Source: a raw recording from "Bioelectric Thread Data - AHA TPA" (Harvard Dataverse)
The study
The authors seed fibrin threads with human iPSC-derived cardiomyocytes (WTC-GCaMP6f line) and 5% human cardiac fibroblasts, intending them to carry excitation between pieces of heart tissue. The collection was made to measure electrical and calcium behaviour under different fabrication and culture conditions.

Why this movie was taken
It is one of several repeated, non-independent trials on a thread, here with no stimuli on the recorded trigger channel. RPMI/B27 culture is inferred from file names. Four panels show one field. Top: voltage-dye camera (di-4-ANEPPS), raw at left, -dF/F (0-2%) at right; motion and vibration dominate it, so it is not a reliable voltage readout. Bottom: GCaMP6f, raw at left, dF/F (0-31.6%) at right, brighter when calcium is higher. Channel identities are inferred from the signals. Change runs black-purple-orange-pale yellow against a running baseline (2 s top, 4 s bottom), lightly smoothed and damped in dim areas. 409 frames of 20 ms, averaged from 1 ms frames, cover the whole 8.18 s; 60 µm per pixel before 2x enlargement. Motion is uncorrected, so edge flicker may be movement and glow beside tissue scattered light. Use of a contraction blocker is not recorded.

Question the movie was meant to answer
Without pacing, does calcium in the thread change over the recording, and if so when, where and how regularly?

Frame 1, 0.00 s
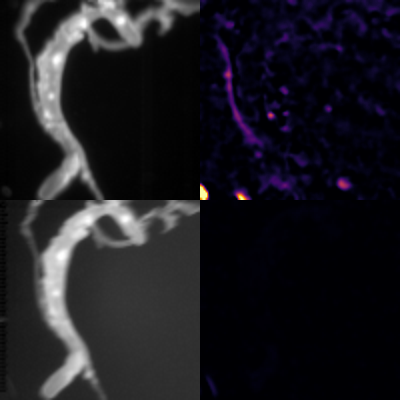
The tissue is an engineered cardiac thread: a fibrin scaffold seeded with human iPSC-derived cardiomyocytes and 5% cardiac fibroblasts, here a thick curved cable with a loop and finer strands attached. In cardiomyocytes generally, an action potential opens L-type calcium channels, and the entering calcium triggers further release from the sarcoplasmic reticulum. Calcium binds troponin to drive contraction, then SERCA and sodium-calcium exchange clear it. Gap junctions pass depolarisation from cell to cell, so a well-coupled thread should fire as one unit. iPSC-derived cardiomyocytes are immature, and many depolarise spontaneously, so with no recorded stimulus the question is whether this thread paces itself, where excitation begins and how regular it is.

At this moment the thread appears to be at rest, between beats or not beating. GCaMP6f fluoresces along the cable, its loop and its lower branch, but that raw brightness probably reflects tissue thickness and the amount of indicator as well as calcium. The dF/F map is almost black throughout, so no part of the cable is in a calcium transient. The streak in the voltage-dye map, along the margin of the thin side strand and on down the cable's outer edge, has no calcium counterpart and is more likely movement than depolarisation. One frame cannot distinguish a diastolic pause from lasting quiescence.

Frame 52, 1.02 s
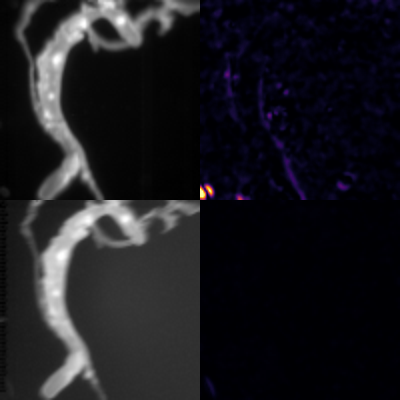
The thread stays in calcium rest for this first second: the GCaMP6f dF/F map remains black along the cable, loop and lower branch, and the raw GCaMP6f signal looks unchanged. In other iPSC-derived cardiomyocyte preparations a calcium transient usually lasts several hundred milliseconds, so a beat of the whole thread is unlikely to have come and gone unseen. The cardiomyocytes are therefore probably holding cytosolic calcium low, with SERCA and sodium-calcium exchange balancing leak, and no pacemaking group has yet driven the rest. A slow drift could be hidden by the running baseline.

In the dye map, faint change fades along the outer side and appears along the cable's inner edge and thin lower strand. This edge-to-edge switch without calcium fits a slight sideways displacement, not a travelling action potential. One quiet second still allows a slow spontaneous rhythm.

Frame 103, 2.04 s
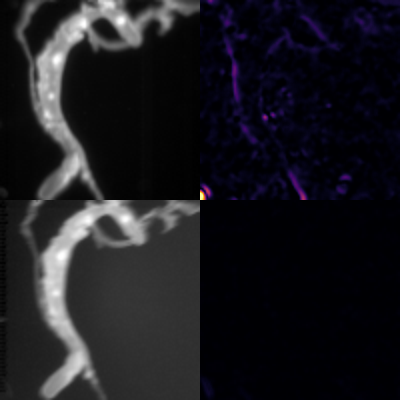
The thread remains in calcium rest through its second second: GCaMP6f dF/F stays black along the cable, loop and lower branch, with no local flash that fails to spread. With about two seconds now free of a beat, any regular rhythm would have to be slower than roughly 30 per minute. Many other iPSC-derived cardiomyocyte preparations beat faster than that, so this thread's pacemaking is slow or absent. Its cells may be holding a stable resting potential through inward-rectifier potassium current, or the few that drift toward threshold may be electrically loaded down by quiet, coupled neighbours. The movie cannot separate these.

In the dye map, the cable's outer and inner edges light up in turn several times, strengthening the earlier reading of displacement. The thread is probably swaying or being vibrated passively, because contraction would normally need a calcium rise, and none appears.

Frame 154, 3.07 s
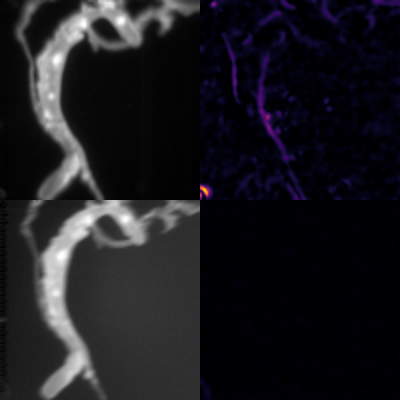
The thread still does not beat: GCaMP6f dF/F stays black along the cable, loop and lower branch, and raw GCaMP6f is steady. With about three seconds now free of a transient, any regular rhythm would have to be slower than roughly 20 per minute. No cluster of cells shows a local rise that dies out at quiet neighbours, so failed conduction from an active pacemaker site looks less likely than the absence of a site reaching threshold. However, each 60 µm pixel pools several cells, so sparks or waves of sarcoplasmic reticulum release in single cells could go undetected.

In the dye map, the cable's outer and inner edges alternate about three times in this second, along much of their length and without a front travelling down the cable. The raw dye images show the cable, loop and strands shifting together by roughly half a micrometre, which again fits the whole specimen being vibrated as a body. The steady glow shows that indicator is present, but not that these cells could fire if stimulated.

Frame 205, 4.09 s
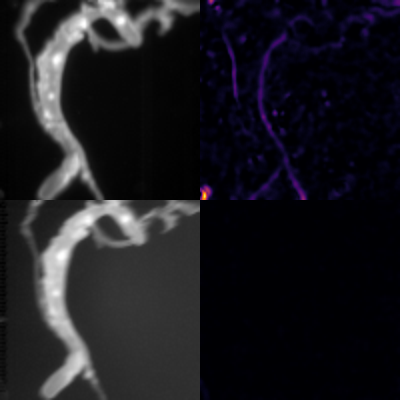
The thread's calcium stays steady through the fourth second: GCaMP6f dF/F remains black along the cable, loop and lower branch, so any regular rhythm would now have to be slower than roughly 15 per minute. The earlier suggestion that the cells hold calcium low went too far, because dF/F shows only that calcium is not changing. The cardiomyocytes could be polarised and relaxed, or they could be injured or persistently depolarised, with sodium channels inactivated and calcium held at a raised plateau. A stimulus or an absolute calcium calibration would be needed to tell these apart.

In the dye map, the outer and inner edges go on alternating two or three times a second, the inner edge sometimes together with the edge of the lower branch. The fork probably shifts with the cable as one body. A spot at the inner edge of the bend persists for most of the second, then fades without any calcium response, so it is unlikely to be a pacemaker site.

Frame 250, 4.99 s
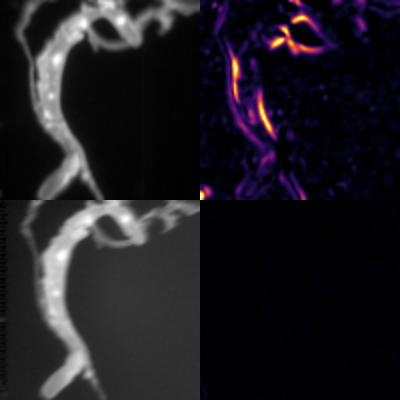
The thread stays at rest to 4.99 s, with no calcium transient: GCaMP6f dF/F averaged over the cable, loop and branch stays within about 0.1% of baseline, so a small transient is not merely hidden by the display scale. Only a drift slow enough to be absorbed by the running baseline, or events in single cells, could go unseen. No pacemaking group has yet driven its neighbours to threshold.

The dye map nevertheless changes. From about 4.4 s, a spot where the cable meets the loop strengthens, and by 4.7 s the middle of the cable's inner edge, the side strand and the loop margins are strongly lit and stay so. This is not sustained bending or tugging. In the raw dye images the cable keeps swaying by about half a micrometre around an unchanged mean position, so the lasting edge signal is probably produced by the map's running 2 s baseline rather than by tissue held in a new posture. The weaker edge alternation on top of it is the same passive sway as before. Nothing here shows contraction, whether local or pulling from outside the field.

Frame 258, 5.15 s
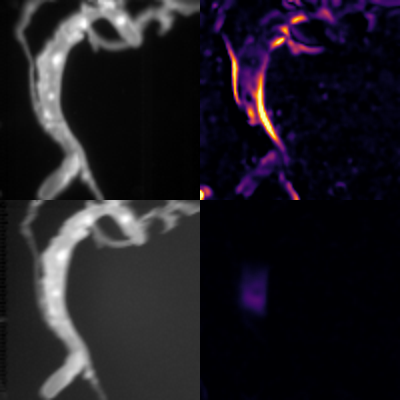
The first calcium transient of the recording begins in the middle of the cable. GCaMP6f dF/F rises faintly at about 5.09 s toward the lower part of this stretch. By 5.15 s it covers a limited segment, still brightest near where it began and extending mainly toward the loop, while the cable beyond, the loop and the lower branch stay dark. Cells here have probably fired an action potential, opening L-type channels and releasing sarcoplasmic reticulum calcium; coupling may have recruited neighbours, though an expanding edge could also be cells rising later or more weakly. The onset inside the cable favours a local origin, but a trigger from undetected tissue remains possible.

Within about one frame of the calcium rise, the raw dye image inside this segment loses roughly 0.4% of its fluorescence, the direction expected for depolarisation, while the lower branch's raw signal does not yet change. First contraction could do the same. Just before onset the cable makes its largest swing so far, still only about 1 µm, so stretch triggering is not excluded but has little support. Notes that leaned toward quiescence or injured cells no longer fit this segment.

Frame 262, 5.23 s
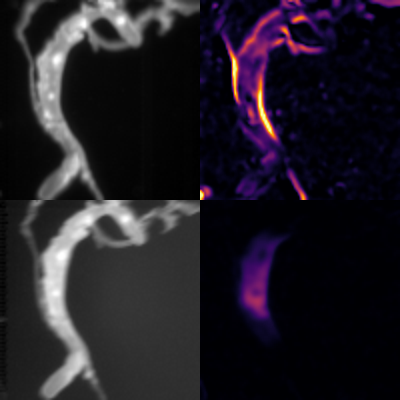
The calcium transient is now spreading along the cable in both directions, as expected if gap-junction current from firing cardiomyocytes is bringing their neighbours to threshold. GCaMP6f dF/F climbs steadily and stays strongest near the first-rising cells. The active stretch first lengthens toward the loop, then a faint rise appears toward the fork by 5.21–5.23 s, while the lower branch and most of the loop remain dark. This graded order favours conduction from a source in the cable over simultaneous firing. The later fork-side rise could reflect weaker coupling there, or cells with smaller or slower transients.

Two small dim patches inside the active stretch roughly match bright spots in raw GCaMP6f, probably dead cells or dense material whose constant fluorescence dilutes the fractional change.

Dye-map signal enters the cable near the loop, then above the fork, around when calcium rises in each place. Depolarisation may contribute, but contraction of newly recruited tissue would also do this.

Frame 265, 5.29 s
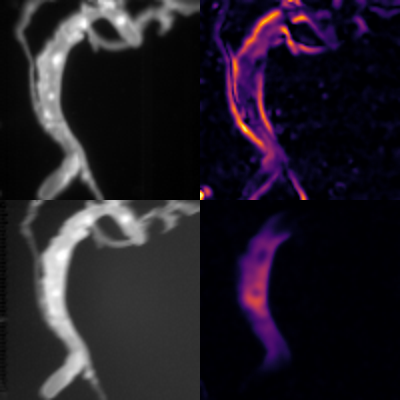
The calcium transient now reaches the fork and the cable's junction with the loop, so nearly the whole main cable joins this beat. GCaMP6f dF/F still climbs near the origin, showing that release and entry there continue to outpace removal, or that the indicator is still catching up. The stretch above the fork goes from barely visible to clearly active within 60 ms, its edge advancing frame by frame. This strengthens the case for conduction through coupled cardiomyocytes and weakens the idea that fork-side transients are simply small. Most of the loop and lower branch remain dark: excitation may be delayed where it must drive more tissue, or those cells may be unresponsive.

In the dye map, the inner edge fades while the lower cable's outer edge strengthens, and the lower branch's edge lights. Newly recruited cells are probably contracting and redistributing tension. Signal entering the fork interior could include depolarisation, but its timing cannot exclude motion.

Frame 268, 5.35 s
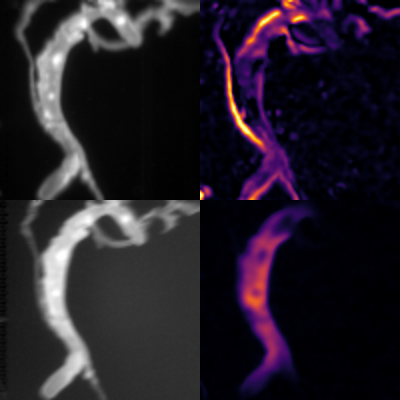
The beat now crosses both ends of the main cable: the calcium transient passes the fork into the lower branch and rounds the top of the loop. GCaMP6f dF/F reaches faintly down the branch from 5.31 s and most of its visible length by 5.35 s, so these cells were late, not unresponsive as the last note allowed. The fork therefore does not block excitation, though the thin lower strand gains only a faint glow near it, possibly scattered light. The rest of the loop is still dark. Taking about a quarter second to cover the 3 mm from first rise to the end of the branch means an advance of only about 1.2 cm/s, which suggests slow conduction, probably from weak coupling or low sodium current in immature cells, although GCaMP6f lag blurs the timing.

Calcium still climbs in the cable, most at the origin, so no decay has begun. In the dye map, the inner edge fades as the outer side and adjoining strand strengthen, consistent with contraction bending the cable. Inside the branch, raw dye fluorescence drops abruptly by about 0.4% at 5.33 s, in the same frame or two as the calcium rise. That timing is compatible with depolarisation arriving with the wave, but also with the first local contraction.

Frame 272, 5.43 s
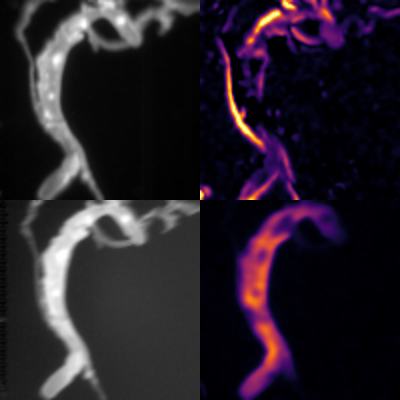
The beat is now invading the loop: the calcium transient rounds its top and, by 5.41–5.43 s, runs down the far limb, while the thin lower rim and the strands beyond stay dark. These may be reached later, or contain too few coupled cardiomyocytes. The visible edge advances at about 1.2–1.5 cm/s, far slower than the roughly 25 cm/s measured in engineered iPSC-cardiomyocyte patches [PMC5705709], though GCaMP6f kinetics and the 20 ms frames make this approximate.

The stretch above the fork now matches the origin in dF/F, and the lower branch has brightened along its visible length, so the origin's earlier lead was largely a head start rather than a stronger response. The origin itself is at its peak, so removal has caught up with release. A dimmer band between these two stretches conducts despite its smaller change.

In the dye map, signal enters the far limb's interior about when calcium rises there. Depolarisation may contribute, but the persistent bright outer strand and retreating inner edge still favour contraction-driven displacement.

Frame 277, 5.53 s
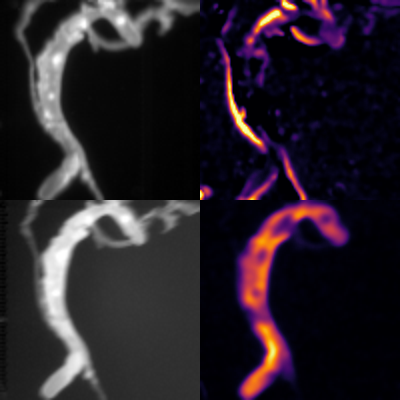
The beat has shifted from spreading to filling: calcium in the first-firing cells levels off while later-recruited tissue keeps rising. At the origin, GCaMP6f dF/F is flat or slightly lower, so removal by SERCA and sodium-calcium exchange now probably matches or exceeds calcium release and entry. The stretch above the fork climbs past it to the strongest signal yet, the lower branch catches up, and the loop's far limb fills to its end. The origin therefore leads in timing, not size. Larger changes downstream could reflect greater calcium release, or less non-responding fluorescence diluting the signal. The loop's lower rim and outlying strands remain nearly dark.

In the raw dye image, the fluorescence loss inside the fork lasts less than 200 ms, from about 5.27 to 5.45 s, and then reverses: the fork becomes brighter than at rest while its calcium still rises. Repolarisation alone would only restore the resting level, so tissue bunching during contraction, or calcium-indicator light reaching the dye camera, must contribute. An action potential may lie under the early loss, but its end cannot be timed here. The thin lower strand's edge strengthens at the same time, as expected if contraction shifts the fork.

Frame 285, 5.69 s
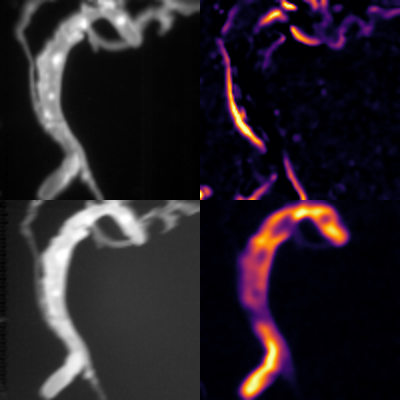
Calcium recovery begins where the beat began, while the last-recruited tissue approaches its peak. In the first-firing cells of the middle cable, GCaMP6f dF/F falls clearly, so calcium removal now exceeds release and entry. SERCA and sodium-calcium exchange are the likely routes, though indicator kinetics slow the apparent decay. The lower branch and the loop's far limb still climb to the strongest signals yet, and above the fork the peak shifts toward the branch. Recovery thus follows the order of activation, as expected when each region runs a similar cycle with its own delay. The loop's rim and outlying strands remain nearly dark.

In the dye map, signal inside the branch and far limb fades while their calcium still rises, as happened earlier at the fork. Repolarisation could contribute, but the fork and origin are by now brighter in the raw dye image than at rest, so contraction or spillover of calcium-indicator light can also cancel the signal. The persistent outer strand and thin lower strand still look like displacement: the cable has moved inward by about 3 µm, with its furthest excursion near 5.6 s, and remains contracted.

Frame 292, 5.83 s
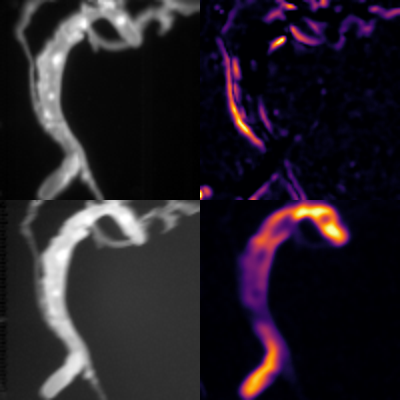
Calcium recovery has now spread from the origin to both the fork and the lower branch, leaving the loop as the last tissue at its peak. GCaMP6f dF/F keeps falling in the middle cable, and the stretch above the fork and the branch drop clearly from their maxima. The loop's top and far limb still rise slightly, then level off. The far limb was invaded after the branch, so its late peak fits conduction delay, although slower calcium handling there could add to it. No region shows a second rise, so the recovering cells are not being re-excited.

The cable is probably starting to relax as calcium leaves troponin. In the dye map, the outer strand and thin lower strand weaken, while change returns along the inner edge and strengthens where the cable meets the loop. Calcium is falling beneath both inner sites, which favours uneven mechanical recoil over new depolarisation. The loop, still near peak calcium, may also be pulling on the relaxing cable.

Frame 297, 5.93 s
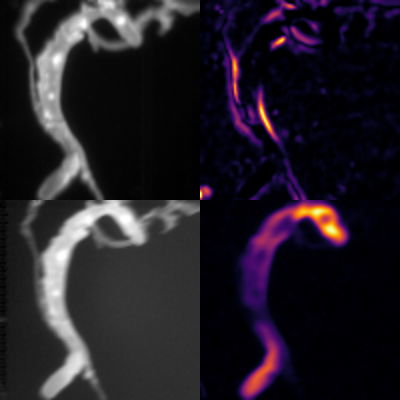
Calcium removal now outpaces release and entry through nearly all of the thread, with the loop the last to turn over. GCaMP6f dF/F drops quickly in the lower branch and above the fork, and continues down in the first-firing middle cable. The top of the loop dims slightly while its far limb stays closest to peak, so recovery still broadly follows activation. The origin remains above baseline more than 0.8 s after its first rise, a long transient that could reflect immature sarcoplasmic reticulum handling, a long action potential or slow indicator decay.

The cable is probably relaxing unevenly. The dye map shows fluorescence loss, so an edge lights when tissue moves off it: the lower outer edge and branch fade while the inner edge above the fork brightens steadily, along with the outer margin higher up. Opposite margins at different levels suggest unbending or tilting, with recoil against a still-activated loop. Calcium falls at both places, arguing against re-excitation.

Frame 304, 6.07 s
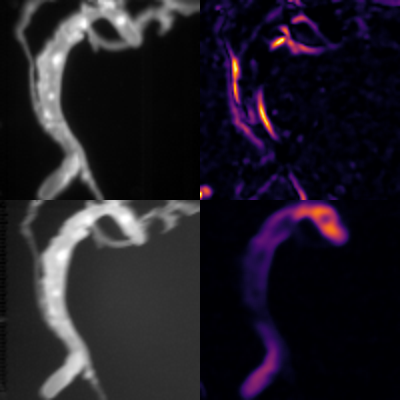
Calcium is now falling throughout the active thread, as the loop joins the recovery. GCaMP6f dF/F drops clearly in the loop's top and far limb, which nevertheless stay highest, while the lower branch loses much of its remaining signal and the first-firing middle cable fades more gently toward baseline. Large drops where much signal remains and small ones where little is left suit calcium removal that slows as cytosolic calcium falls, through SERCA and sodium-calcium exchange, although indicator unbinding also shapes this tail. No site rises again, so one beat is winding down and its regularity remains unknown.

The loop is probably relaxing mechanically too. Dye-map change strengthens along its near margin and lower rim as its calcium falls; the rim shows almost no calcium transient, so it is probably being moved by its neighbours. The inner edge above the fork stops strengthening and shortens slightly, suggesting that the recoil there is nearing its limit.

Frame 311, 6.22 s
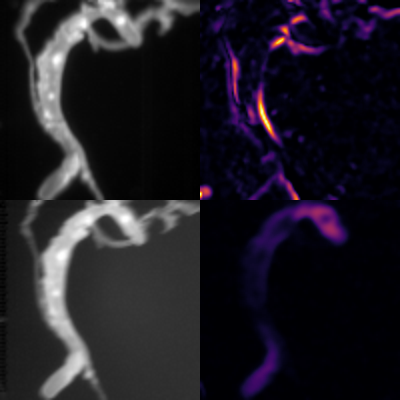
Calcium removal is now close to finished in the cable and well advanced in the loop. GCaMP6f dF/F falls smoothly everywhere: the first-firing middle cable is barely above baseline about 1.1 s after its first rise, the lower branch has only a weak signal, and the loop's top and far limb, still highest, drop most. The same activation order thus persists through recovery, and SERCA and sodium-calcium exchange are probably restoring diastolic calcium. No second rise starts at the origin, so any next beat must wait.

Mechanical relaxation of the cable is essentially complete. Its inward displacement, about 3 µm at the height of the beat, had fallen to about half a micrometre by 6.0 s, and the inner edge above the fork now strengthens and lengthens as the cable swings by less than a micrometre, the same size as its resting sway. Edges of the branch and thin strand form a V at the fork, as they did in swings at rest. Strands beyond the loop also change without visible calcium, so they are probably swaying passively. Because the dye map's 2 s baseline may include the contracted posture, much of the lasting edge signal may simply mark return to rest.

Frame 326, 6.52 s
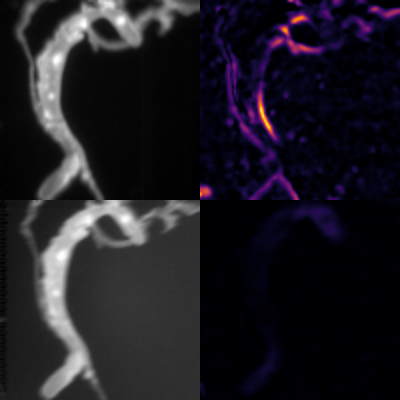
The thread is completing its return to diastole, with no visible sign of a second beat. GCaMP6f dF/F fades smoothly to a trace in the cable and lower branch, and the loop's far limb, the last to peak, loses most of its remaining signal. SERCA and sodium-calcium exchange have probably removed nearly all the calcium this beat released. Full restoration cannot be judged, because dF/F compares against a running baseline. The first-firing cells stay dark 1.4 s after their onset, so they are not yet re-exciting the thread.

The cable is mechanically back at rest, with only passive sway left: its position swings by a few tenths of a micrometre, the inner edge above the fork strengthens and then eases, and the V at the fork disappears as the branch's opposite edge lights, then returns within about 0.3 s. No calcium change accompanies these reversals. The lasting inner-edge signal is probably posture relative to a baseline that includes the contraction, rather than continuing movement.

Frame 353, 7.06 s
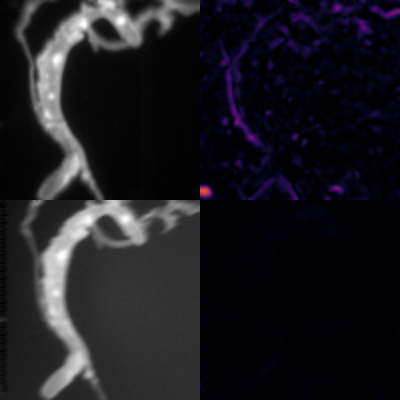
The thread is back in diastole as far as GCaMP6f can show. The last residual dF/F, in the loop's far limb, fades smoothly to almost nothing by about 6.98 s, and no site rises again. The cells that fired first have now been quiet long enough that their sodium channels have probably recovered, so slow or absent drift to threshold, rather than refractoriness, probably limits the next beat. At least 5.1 s of quiet preceded this beat, so a regular rhythm would be slower than 12 per minute and its next beat would fall after the recording ends; a beat before then would mean irregular firing.

In the dye map, the inner-edge signal above the fork and the loop margins fade, most of the loss falling between 6.62 and 6.78 s. The cable does not change position beyond its usual sway during this fade, so it is more likely the contracted posture leaving the 2 s baseline than the thread settling. Weak edge alternation remains, matching the passive sway seen before the beat.

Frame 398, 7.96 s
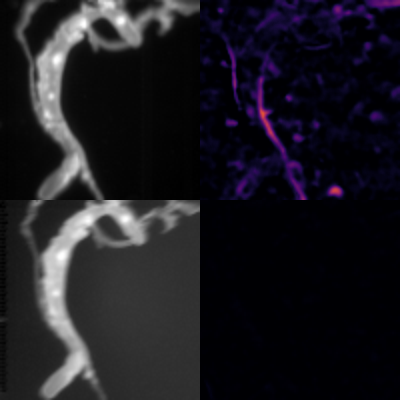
The thread remains in diastole, with no second beat by 7.96 s. GCaMP6f dF/F stays black in the cable, loop and branch, including the cells that fired first, about 2.9 s after their onset. That pause is still shorter than the 5.1 s of quiet before the beat, so it does not show whether pacing is slow and regular or sporadic. The thread can evidently fire and conduct without recorded pacing, but a single transient gives no interval to measure.

Passive sway probably continues: dye-map change alternates between the cable's outer and inner edges about four times a second, then favours the inner edge and is strongest there at 7.96 s. No calcium rise accompanies these swings, which are about as large as most of those before the beat. Displacement of this kind is therefore not enough by itself to excite the cells at once, which weakens the stretch-trigger idea without excluding it, because the swing just before calcium rose was somewhat larger.

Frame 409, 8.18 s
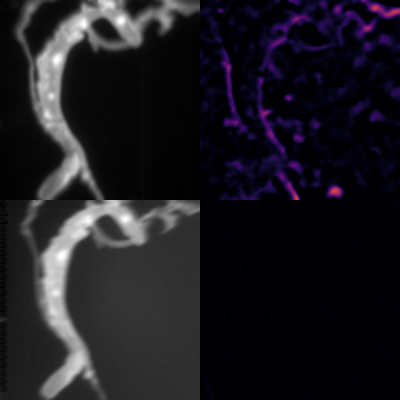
The thread ends the recording in diastole: GCaMP6f dF/F stays black in the cable, loop and branch, about 3.1 s after the only beat began. Passive sway continues. Dye-map change leaves the cable's inner edge by 8.06 s, appears along the outer edge by 8.10–8.14 s and returns to the inner edge by 8.18 s. A cycle of roughly a quarter second is far quicker than this thread's calcium transient of more than a second, so vibration fits better than contraction. The strands beyond the loop strengthen in the last 0.1 s, but with a swing of about 1 µm like those they made throughout the quiet periods, so this needs no pull from outside the field.

So, without recorded pacing, this thread's calcium rose once, from about 5.1 s in the middle cable, spread both ways into branch and loop, and cleared by about 7 s. That shows coupled, excitable tissue, but regularity remains unresolved. Local pacemaking is the simplest trigger; stretch or unseen tissue is not excluded.

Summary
Cardiomyocytes couple excitation to calcium: an action potential opens L-type channels, the sarcoplasmic reticulum releases more calcium, and SERCA and sodium-calcium exchange clear it. Gap junctions let firing cells recruit neighbours. This thread showed no calcium transient until about 5.09 s, when GCaMP6f dF/F rose in the middle cable. The rise spread both ways, reaching the fork and loop junction by 5.29 s, the lower branch by 5.35 s and the loop's far limb by 5.43 s. The origin peaked near 5.43 s, the branch near 5.7 s and the far limb near 5.83 s. Recovery broadly followed activation, leaving only a trace by 7 s and none visible through 8.18 s.

The thread contracted with this beat: the middle cable moved inward by about 3 µm, furthest near 5.6 s, and was nearly back by 6.0 s. Outside the beat, the specimen only swayed, by about half a micrometre and three to four times a second. Strong dye-map edges about half a second before the beat and again as it ends are not tugging, because the mean position of the tissue is unchanged before calcium rises. The map's running baseline, which includes the contracted posture, probably creates them, and the same edges appear around the beat in three sister recordings. Stretch triggering therefore has little support.

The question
Yes, calcium changes without recorded pacing: one transient began in the middle cable at about 5.09 s, crossed the main cable, lower branch, loop top and far limb, and cleared by about 7 s. The loop's lower rim and outlying strands showed little or no response. The movie answers "when" and "where" clearly, but regularity only partly. The dark map at 0.00 and 4.99 s, spread at 5.43 s, late loop signal at 6.07 s and dark map at 8.18 s show this. One event gives no interval; a regular rhythm would have to be slower than about 12 per minute. Three sister recordings without pacing, which are not independent, each also show a single transient in 8.18 s, again starting in the middle cable, which fits slow firing from a recurring site but does not establish a rhythm. Slow changes, single-cell events and a trigger outside the field cannot be excluded.

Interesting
1. Excitation begins inside the cable and travels both ways at about 1.2–1.4 cm/s, far slower than the roughly 25 cm/s reported in engineered iPSC-cardiomyocyte patches [PMC5705709]. A local pacemaker and weak coupling could explain this. I am confident of the order, fairly confident of the speed and less so of the cause. In sister recordings the delay from this part of the cable to the fork varied from under 0.1 s to about 0.4 s, so conduction just above the fork may be marginal. Repeated beats, faster imaging, end pacing and connexin-43 staining would test it.

2. The loop's rim and outlying strands barely respond although neighbouring tissue fires. They may lack coupled cardiomyocytes, leaving gaps in conduction. Confidence is moderate, since thin tissue gives weak signal and dim areas are damped. Pacing those strands directly, then staining for troponin, fibroblasts and GCaMP, would show whether cells are absent, inexcitable or uncoupled.

3. A brief fluorescence loss of about 0.3–0.6% in the raw dye image travels with the calcium front, within about a frame of it, from the origin to the fork, branch and far limb. It could include depolarisation, but confidence is low because contraction moves the same tissue. The tissue later becomes brighter than at rest, so the fading of this signal cannot be read as repolarisation alone; bunching or spillover of calcium-indicator light may add to it. Repeating with blebbistatin, ratiometric dye imaging and microelectrodes would separate voltage from motion.

